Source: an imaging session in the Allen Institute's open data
# Somatostatin cells in visual cortex signal a picture change, then respond more strongly if the mouse is roused

When a repeating picture is swapped for another, adaptation predicts a large response to the first flash and smaller ones after it. The somatostatin (Sst) interneurons in this patch of mouse primary visual cortex did something else. Eight of ten responded reliably more to the second flash of the new picture than to the first.

Two processes appear to overlap in that delayed peak. The change itself strengthens the late part of the visual response. Then, if the mouse stirs, licks or dilates its pupil, the following responses are scaled up as well. The two could be separated here because this mouse let most changes pass, often without walking or licking. One cell broke the pattern: it marked the first flash sharply and fell quiet between flashes when the animal became aroused.

## The cells and the experiment

From other work, Sst cells collect excitation from nearby pyramidal neurons and return inhibition, largely to their dendrites. The excitatory synapses they receive typically strengthen during a burst of input, so their inhibition arrives with a delay (Stachniak et al., 2023, in somatosensory cortex). They inhibit, and are inhibited by, VIP interneurons. Their responses grow as a stimulus becomes familiar over days (Hayden et al., 2021).

This session from the Allen Institute followed Sst cells 275 µm deep, roughly lower layer 2/3, in a six-month-old male mouse. The calcium indicator GCaMP6f reported their activity 31 times a second. Ten clear cell bodies are the subject here. Eight further patches, probably dendrites or out-of-focus cells, showed the same average effects of change and arousal.

For an hour, one of eight natural pictures flashed for 250 ms every 750 ms. The mouse earned water by licking when the picture changed. It had seen these pictures in 39 earlier sessions, but this was its first session with occasional omitted flashes. Five minutes of grey screen came before and after the task, and a film closed the session.

The mouse performed poorly, though above chance. It licked in time for 53 of 245 changes (22%). It licked for 4 of 34 sham changes (12%), in which the picture stayed the same, and for 11% of all 745 repeats at which a change could have come (p < 0.001 against real changes). Five further changes brought free water. It walked slowly, in short bouts, for about a quarter of the hour.

Below, a response of 1 is a cell's adapted level: its average response to the same picture from the ninth flash onward.

## 1. Most of the cells are silent until a picture appears

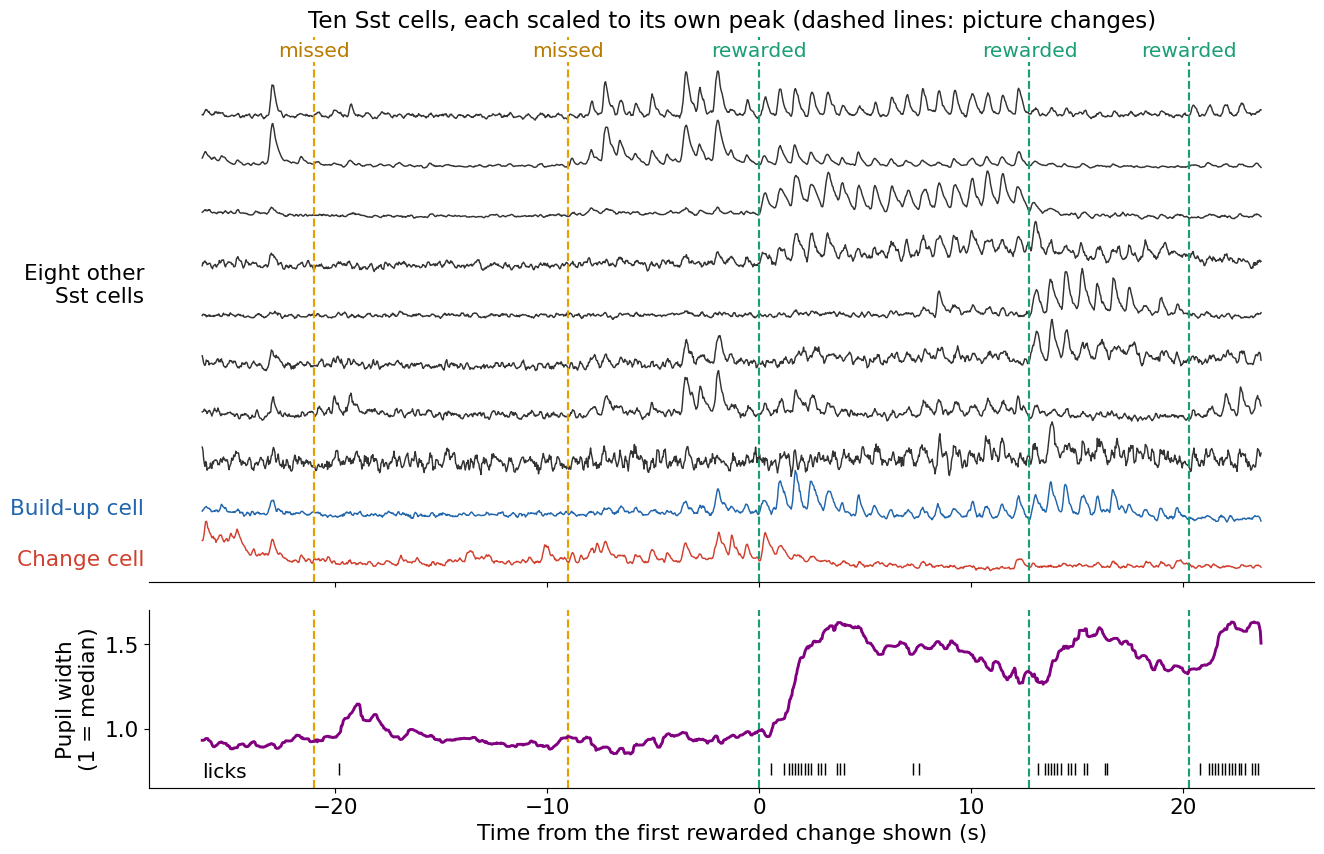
The traces show the cells pulsing with the flashes, and different pictures recruiting different cells. All ten were excited by pictures. Of the 80 pairings of cell and picture, 76 gave clear excitation and none gave suppression. Calcium began to rise 35–85 ms after picture onset and peaked at 200–285 ms. The median cell brightened by 33% for its best picture, and typically three pictures drove it to more than half of that. The ten cells together identified the picture on 68% of single held-out flashes, where chance is 12.5%.

Without a picture there was very little activity, although sparse spikes would go unseen. In nearly ten minutes of grey screen, six cells produced no detectable calcium event, two produced two or three, and only two were regularly active. One of those two was active only before the task, with 58 events then and one afterwards. The 185 omitted flashes yielded just three events across all ten cells, against about 260 for as many real flashes, even though these were the first omissions of the mouse's life. This agrees with other recordings in this task, in which omissions excite VIP cells and slightly lower Sst activity (Najafi et al., 2025).

The film raised average activity to a median of 3.8 times its level in the task. Much of that is expected, since the flashes filled only a third of the time. Most of these cells probably rest below threshold and fire when enough neighbouring pyramidal cells are driven by the scene.

## 2. A change adds activity late in the response

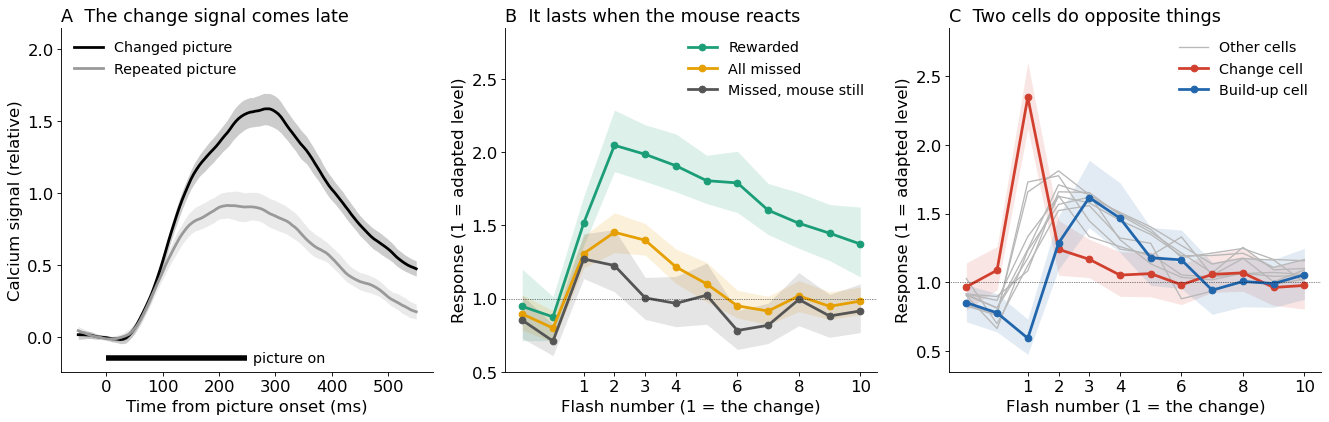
The average response rose from 0.82 on the last flash before a change to 1.35 on the change itself. Nine of ten cells increased. The starting value is below 1 partly because changes came only after the mouse had stopped licking for a while.

The extra activity was not spread evenly in time (panel A; shading gives 95% intervals). For the first 100 ms, changed and repeated pictures raised average calcium almost equally, with a ratio of 1.13 (95% interval 0.97–1.32), although three cells were already 1.5 to 1.7 times higher. The further rise up to 250 ms was twice as large for a changed picture, with a ratio of 2.06 (1.76–2.41). The response therefore reached half its height 20 ms later, although it ended much higher. Not every large response is late in this way: a wide pupil doubled the early and late parts alike. Repetition mainly trims the sustained part of the response.

This signal did not need an action. On 81 changes the mouse neither licked nor walked, and the response still rose from 0.71 to 1.27. Nor did it clearly predict success: the first response was 1.52 on rewarded changes and 1.31 on missed ones, a difference within chance (p = 0.14). The cells identified the new picture equally well in the two cases, 62% and 65% of the time. The mouse's failures were thus not failures of the picture to reach these cells.

A likely mechanism is that a new picture recruits unadapted pyramidal cells, which fire for longer, and that strengthening synapses convert this longer input into late Sst firing. Pyramidal cells were not recorded, so this is an inference.

## 3. The second-flash peak mostly follows the animal's reaction

Across all changes, the first three responses were 1.35, 1.58 and 1.53. That average blends different time courses (panel B). After rewarded changes the sequence was 1.52, 2.05 and 1.99. The enhancement then faded over roughly 15 seconds, well beyond the four seconds or so of drinking. When the mouse stayed still, the sequence was 1.27, 1.23 and 1.01, and only two cells still grew significantly from the first flash to the second.

Missed changes were not all ignored. A resting mouse started to move within 1.5 seconds after 31% of them, against 11% when the picture stayed the same, and 22% of misses were followed by a lick that came just too late. The pupil widened by 7% on average, against 3% after shams and 23% after rewarded changes. Among missed changes, the more the pupil widened, the more the second response exceeded the first (rank correlation 0.51). The delayed peak therefore needs no water.

Reward seemed to add nothing of its own. Flash number, pupil, walking and licking predicted a response of 1.94 over the second to fifth flashes after rewarded changes in held-out data, and the measured value was 1.94. Knowing when water arrived did not improve the predictions.

The probable sequence is that a change excites the cortex, sometimes rouses the animal, and the arousal feeds back in time for the next flash. The evidence is correlational. An especially noticeable change could produce both the stronger response and the reaction.

## 4. Arousal multiplies visual responses

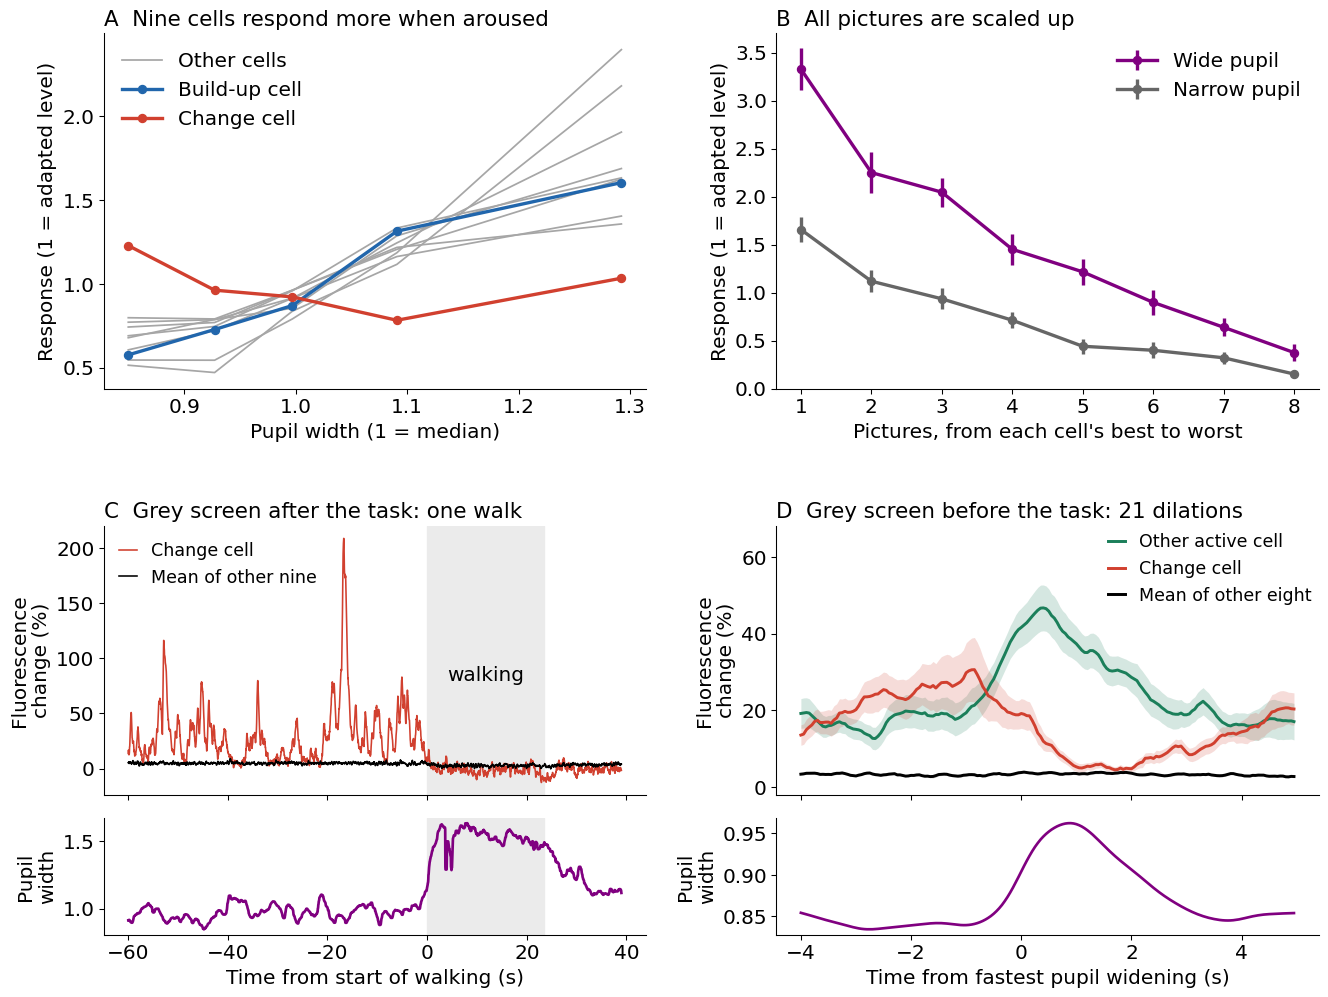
The same scaling operated well away from changes. Between the fifth of flashes with the narrowest pupil and the fifth with the widest, the average response grew from 0.74 to 1.66. Nine cells increased, by factors of 1.7 to 4.3 (panel A). Responses to good and poor pictures grew by similar factors, about 2 to 2.8 between the narrowest and widest thirds (panel B; bars are standard errors). Picture identity became easier to read, rising from 61% to 75% correct.

Arousal alone did not wake silent cells. On the grey screen after the task, the mouse once walked for 23 seconds with its pupil about 50% wider than usual, and they stayed silent (panel C). It could, however, excite a cell that was already firing. The cell that was spontaneously active only before the task brightened with 18 of the 21 pupil dilations in that period, on average from 17% to 41% above baseline (p < 0.001; green in panel D).

Simple artefacts do not account for the larger visual responses. The effect was still 1.8-fold with the mouse neither walking nor licking, and 2.2-fold with horizontal gaze held to a narrow range. It survived complete subtraction of the surrounding tissue's glow. Movement changed the resting brightness of these nine cells by at most 15%, in both directions, whereas all nine responded more. A wider pupil does admit more light, but responses best matched the pupil as it would be 0.6 seconds later, which suggests a shared internal cause.

One influential model has arousal exciting VIP cells, which then shut Sst cells off. Nine of these cells contradict its simple form. They agree with findings that locomotion increases Sst responses during visual stimulation (Pakan et al., 2016; Dipoppa et al., 2018). Dipoppa and colleagues also found increased activity on a grey screen, which only one cell showed here, although this mouse offered just 43 seconds of such movement. The gain may combine stronger pyramidal input with direct excitation by acetylcholine, too weak on its own to make a silent cell fire.

## 5. One cell detects change and is suppressed by arousal

The cell drawn in red, called the change cell here, behaved as adaptation predicts. Its response jumped from 1.09 to 2.35 at a change and fell to 1.24 on the very next flash. The jump appeared in both halves of the session and when the mouse was still. The surrounding tissue showed no such sharp peak, so the signal was the cell's own.

This was also the most spontaneously active cell, and that activity stopped with arousal (panels C and D above). It produced 97 calcium events on the grey screen. None fell in the 67 seconds when the pupil was wide, where about 11 were expected (p = 0.004). During the task, its signal between flashes fell from 23% above baseline at the narrowest pupil to 6% at the widest. Three to seven seconds after a reward its mean signal was 10%, against 23% after a miss, and it was still halved at 15–20 seconds. Its flash responses were less affected, falling by a statistically uncertain 20% with a wide pupil.

The arousal that follows a reward may therefore shift which Sst cells supply inhibition: most grow more active while this one withdraws. Other work offers a candidate explanation. Martinotti-like Sst cells are most active during running, whereas a faster-spiking, non-Martinotti type prefers quiet, synchronized states (Bugeon et al., 2022). The change cell might belong to that second type, or might receive unusually strong VIP inhibition. Both are guesses about a single neuron.

## 6. The previous picture primes the next response in two cells

The cell drawn in blue, the build-up cell, was the only one whose response dipped at a change, from 0.78 to 0.60. It then climbed to 1.3 on the second flash and 1.6 on the third. A smaller climb, from 0.75 to 1.16, remained when the mouse was still, so arousal is not the whole explanation.

Its response to a new picture depended on what had come before. It was 2.4 times larger after one of its three best pictures than after one of its three worst. Simple fatigue predicts the opposite. One other cell showed this priming clearly, at 1.4-fold, but the remaining eight averaged only about 5%.

Omissions gave a separate test, because they lengthen the pause without changing the picture. The average cell hardly noticed: its next response was 1.04 times normal. The change cell, however, responded 41% more, as if rested, or about half that once the fading calcium from earlier flashes is allowed for. The build-up cell responded 22% less, as if it had lost momentum. Each shifted in the same direction as it did at a change.

Inputs that weaken with use in one cell and strengthen with use in the other could explain both tests. Sst cells with each kind of adaptation have been described during sustained stimulation (Heintz et al., 2022). One caution applies to the priming. Leftover calcium can make the indicator respond more strongly to the next burst. In estimates of firing, priming persisted in the two clear cells but was not reliable for the population (p = 0.07).

## 7. Strength holds over the hour while preferences shift with gaze

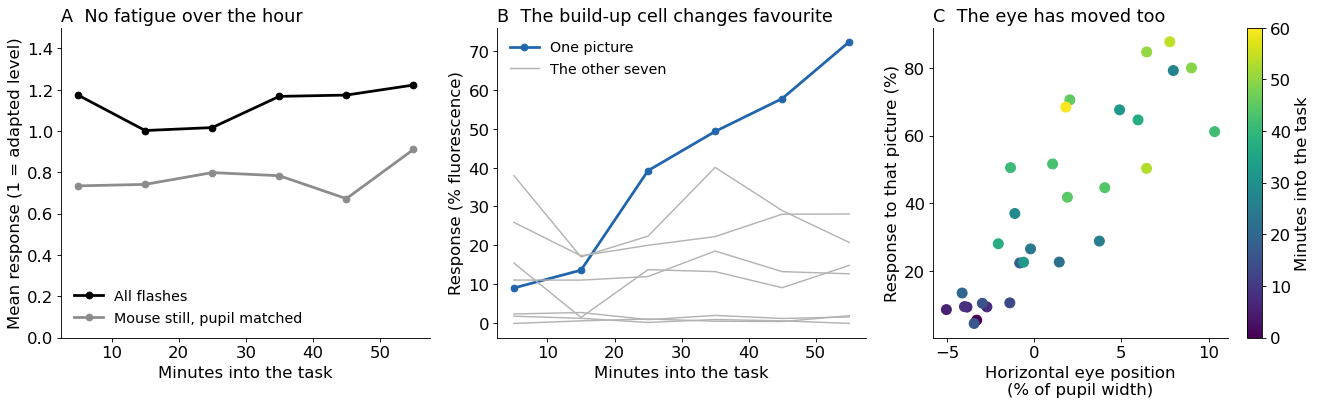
The cells did not tire (panel A). With the mouse still and pupil size matched, the average response was 0.74, 0.79 and 0.78 in successive thirds of the task.

Their preferences were much less steady. A cell's profile across the eight pictures correlated at a median of 0.61 between the first and last thirds, against 0.92 when time was shuffled. Nine cells shifted significantly. The build-up cell's response to one picture grew eightfold, from 9% to 72%, turning a weak stimulus into its favourite (panel B).

That looks like rapid learning, but the eye was also drifting sideways. Across 30 runs of that picture, the response tracked eye position as closely as it tracked time, with a rank correlation of 0.87 for each (panel C), although some growth remained at similar eye positions. Across cells, gaze explained an extra 5.7% of the held-out variance in responses. Elapsed time explained 3.5% alone and only 1.2% once gaze was known. With eye position matched, early and late profiles correlated at about 0.85.

Most of the apparent retuning is therefore probably the picture sliding across fixed receptive fields. The remainder could be plasticity, imperfect eye tracking or a slow shift of focus, since resting brightness drifted by about 40% in three cells, the build-up cell among them. Although Sst cells pool many inputs, these ones appear sensitive to just where a scene falls on the retina.

## What this suggests about the circuit

In this one mouse, Sst activity was set by the picture, adjusted by what had been shown in the last few seconds, and scaled about twofold with arousal. Within the task, activity was greatest in the seconds after a rewarded change, when the animal had already made its decision.

If calcium reflects the inhibition these cells deliver, the first 100 ms of a new picture meets on average little more Sst inhibition than a repeat does, and the heavier inhibition follows. One guess is that this lets a change pass to other areas and then restrains the aroused cortex. Testing it would require recording the pyramidal cells as well. The two contrary cells show that neighbouring Sst neurons can follow opposite rules, but ten cells cannot say how common each rule is.

